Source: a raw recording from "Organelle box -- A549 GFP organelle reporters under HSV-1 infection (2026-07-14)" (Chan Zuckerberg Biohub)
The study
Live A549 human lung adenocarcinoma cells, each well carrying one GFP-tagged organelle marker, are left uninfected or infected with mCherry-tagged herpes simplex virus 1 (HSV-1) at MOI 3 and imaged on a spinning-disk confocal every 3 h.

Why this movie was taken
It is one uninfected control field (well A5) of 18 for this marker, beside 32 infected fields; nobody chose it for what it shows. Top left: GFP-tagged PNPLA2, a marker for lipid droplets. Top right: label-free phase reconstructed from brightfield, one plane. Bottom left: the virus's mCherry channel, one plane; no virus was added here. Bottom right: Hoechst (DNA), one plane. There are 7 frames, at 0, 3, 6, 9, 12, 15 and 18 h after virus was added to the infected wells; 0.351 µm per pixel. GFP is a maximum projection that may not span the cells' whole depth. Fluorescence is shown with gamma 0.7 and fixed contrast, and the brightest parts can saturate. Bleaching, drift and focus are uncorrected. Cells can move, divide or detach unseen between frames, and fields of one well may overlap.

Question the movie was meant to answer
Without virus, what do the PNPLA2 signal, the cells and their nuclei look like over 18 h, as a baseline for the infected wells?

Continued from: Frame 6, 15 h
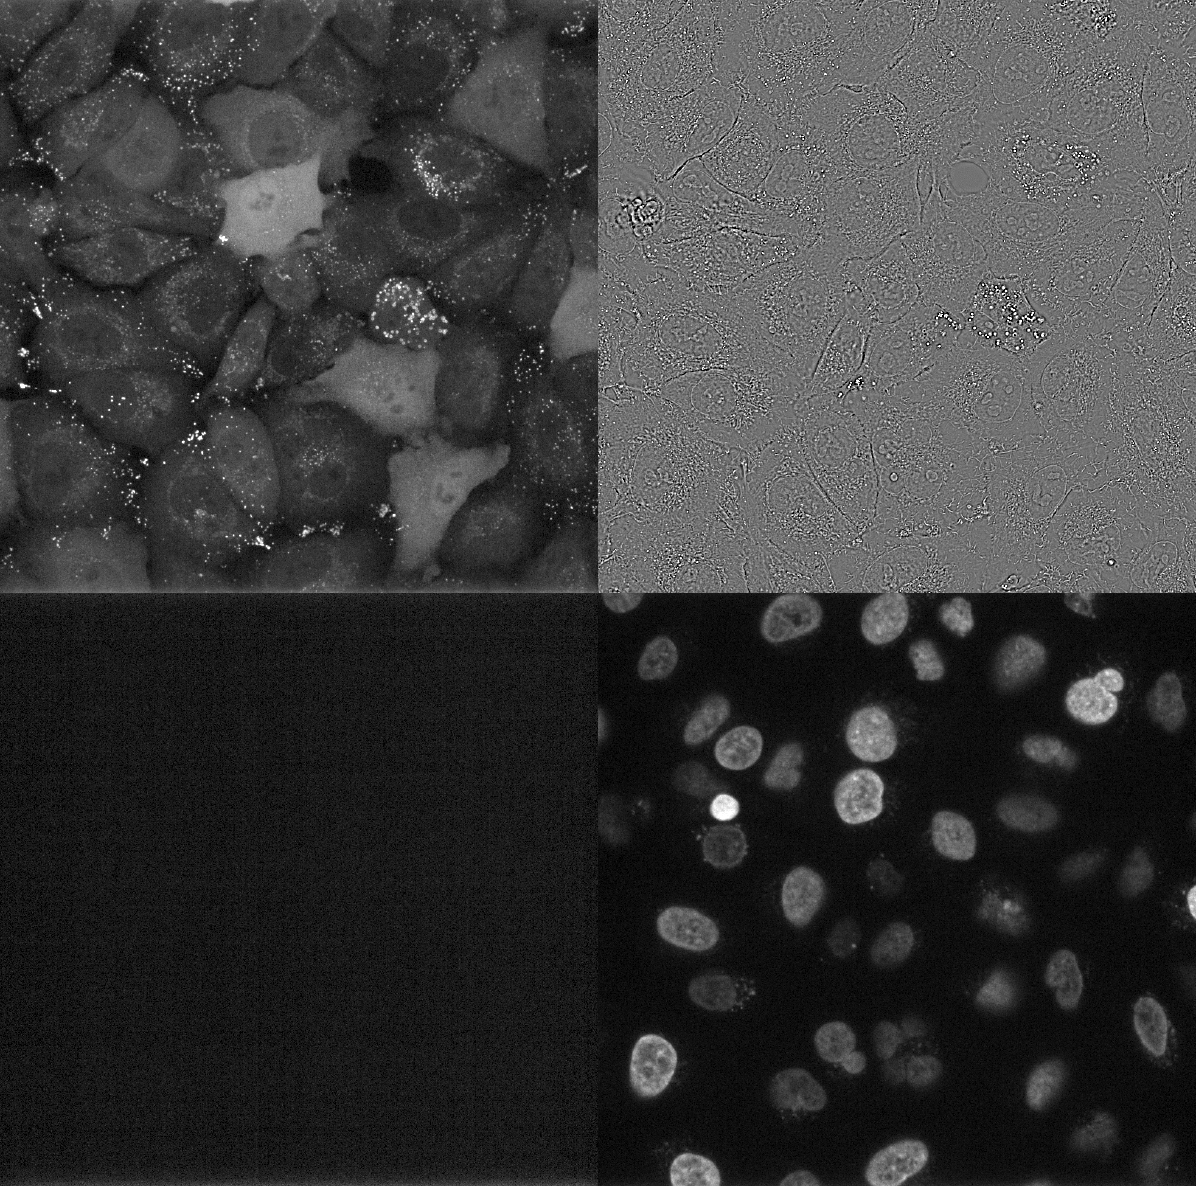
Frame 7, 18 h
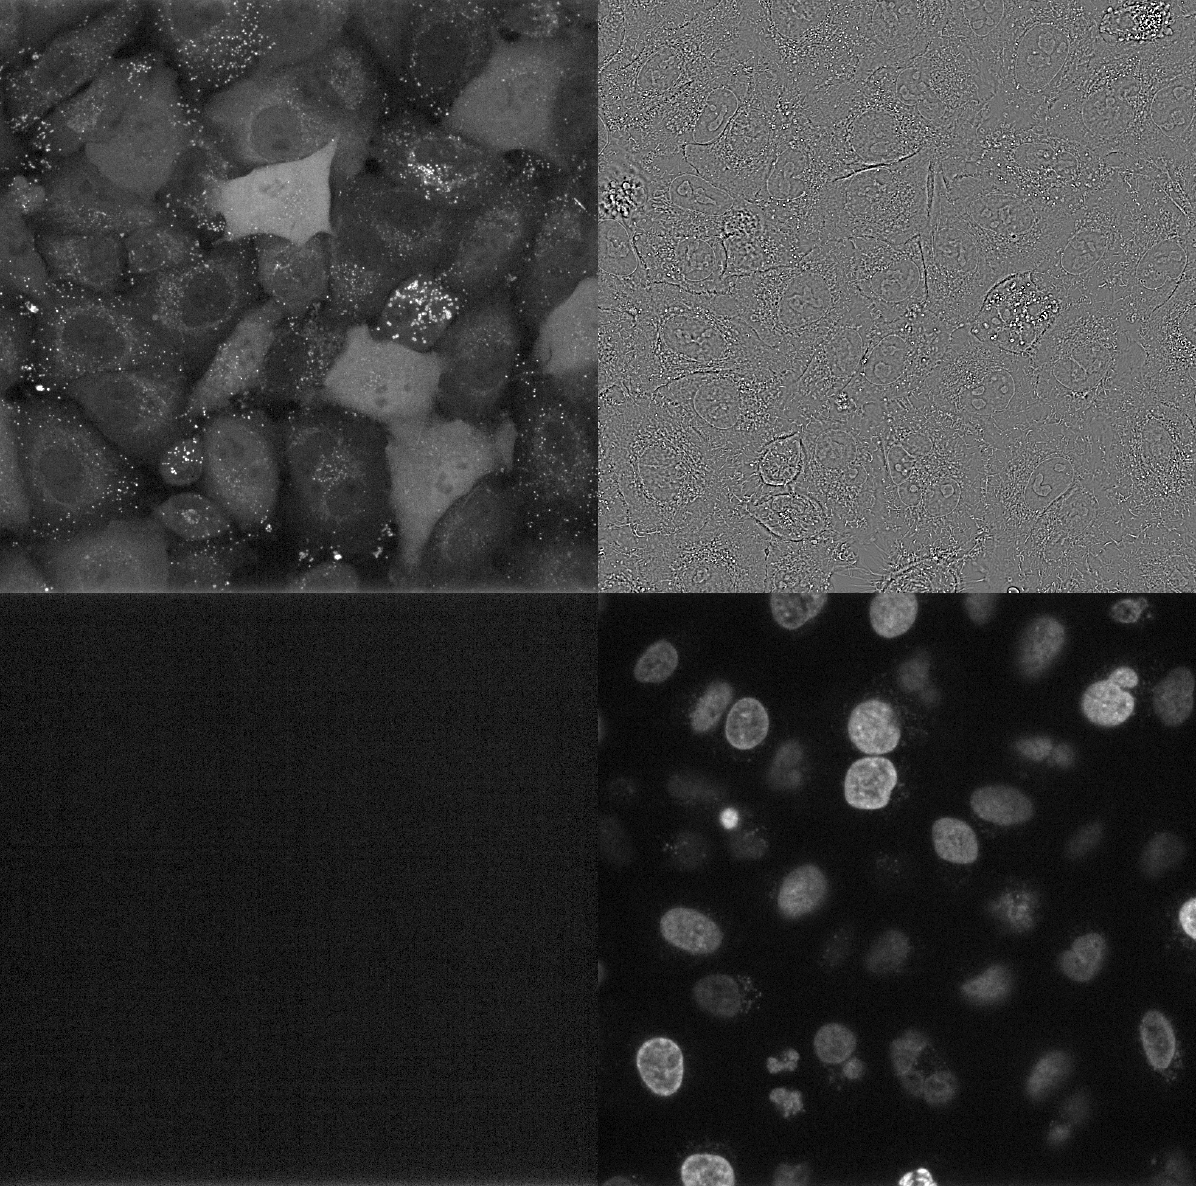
The uninfected cells still divide at 18 h. In the lower monolayer, a broad cell with one large nucleus has become two small rounded cells with ragged chromatin masses, fitting telophase. Bright PNPLA2 puncta are far more numerous in the upper daughter. A similar clump lay in the seam beside the parent at 15 h and has largely gone, so this daughter may have drawn in or overlapped it; unequal droplet partition is not shown. The spindle-shaped cell near the pyknotic body has probably divided too, leaving two smaller cells with dim nuclei, which supports early condensation for its bright-rimmed nucleus at 15 h. At the lower edge, a rounded cell with retraction fibres and dense chromatin is probably mitotic.

The droplet-rich central cell stays compact, its nucleus mottled but neither dividing nor fragmented. Prolonged contraction is the simplest reading, though slow decline remains open. In the other droplet-rich cell, the arc of puncta and granules has loosened.

Neighbours have closed the central gap. The pyknotic nucleus, fairly steady until now, has dropped from about 69 to 29 µm² and dimmed, fitting breakdown or clearance, though a shift out of the plane could contribute. The brightest cell stays diffuse. With mCherry blank throughout, the infected wells need comparison with this baseline of division, irregular nuclei, occasional death and mobile PNPLA2 puncta.

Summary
These A549 cells grow, crawl and divide while PNPLA2, the lipase that starts triglyceride breakdown, sits partly on puncta, probably lipid droplets, and partly in a diffuse pool. The balance differs between neighbours: the brightest cell stays almost wholly diffuse from 0 to 18 h. Puncta are brightest and coarsest at 0 h. By 3 h the brightest fall by about 44% in number while the diffuse pool dims by about 16%, so uniform bleaching explains only part; droplet turnover, lipase redistribution or focus may add to it.

Open space falls from about 22% of the field at 0 h to 5% at 6 h, and the central gap closes by 18 h. Division recurs: a metaphase-like plate at 0 h, a probable division on the right by 3 h, separating chromatin at 9 h, a diffuse cell replaced by two by 12 h, three probable divisions by 15 h, and a telophase-like pair at 18 h. One cell probably missegregated its chromosomes by 9 h, then failed cytokinesis, and stays multinucleated to the end. Droplet-rich cells carry their puncta and refractile granules with them as they reshape; one narrows at 9 h, re-spreads at 12 h, then stays compact at 15–18 h. A pyknotic nucleus persists, then shrinks sharply at 18 h. A nearby blebbed, granular body without an intact nucleus, probably a dead cell, keeps PNPLA2 puncta throughout.

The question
The movie answers it partly. Without virus, PNPLA2 keeps punctate and diffuse pools in every frame, with strong cell-to-cell variation. The monolayer fills in, and most nuclei remain smooth interphase ovals. Division, lobed, budded or multiple nuclei, cell rounding and occasional pyknosis all occur without infection, so none alone indicates HSV-1. mCherry stays blank, setting the background for viral signal.

The early loss of bright puncta recurs in three other control fields, one from this well and two from another, so it belongs to the baseline, though its cause is unknown. One field cannot give rates or the range between fields. The other control fields, imaged identically, are needed before attributing PNPLA2 changes in infected wells to virus.

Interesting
1. In the brightest cells, PNPLA2-GFP signal over the nucleus matches or slightly exceeds the cytoplasm, with few puncta. Dark holes in it match the nucleoli seen in phase, so the signal is probably truly nucleoplasmic, not overlying cytoplasm. A large diffuse pool is expected: in HeLa cells only about 38% of wild-type ATGL was in the droplet fraction (PMC3669214). Nuclear entry may mean cleavage that frees GFP, or very high expression; either is a guess. A neutral-lipid dye, oleate loading and an anti-GFP blot would separate these.

2. The cell with several nuclei survives from 12 to 18 h, flat and with PNPLA2 puncta. Two profiles at 9 h became one cell at 12 h, so missegregation followed by failed cytokinesis seems likely, though the events fell between frames. Imaging labelled histone and membrane every few minutes would test this, and cGAS staining would show whether DNA sensing begins, which could affect a response to HSV-1.

3. The droplet-rich central cell stays contracted at 15–18 h. Its nucleus is mottled then, but also at 3 and 6 h, so mottling is not a sign of mitosis or death; overlying granules may cause it. Whether the cell is stressed by lipid is unknown. A caspase reporter and lipid dye, with a Hoechst stack followed for longer, would tell.

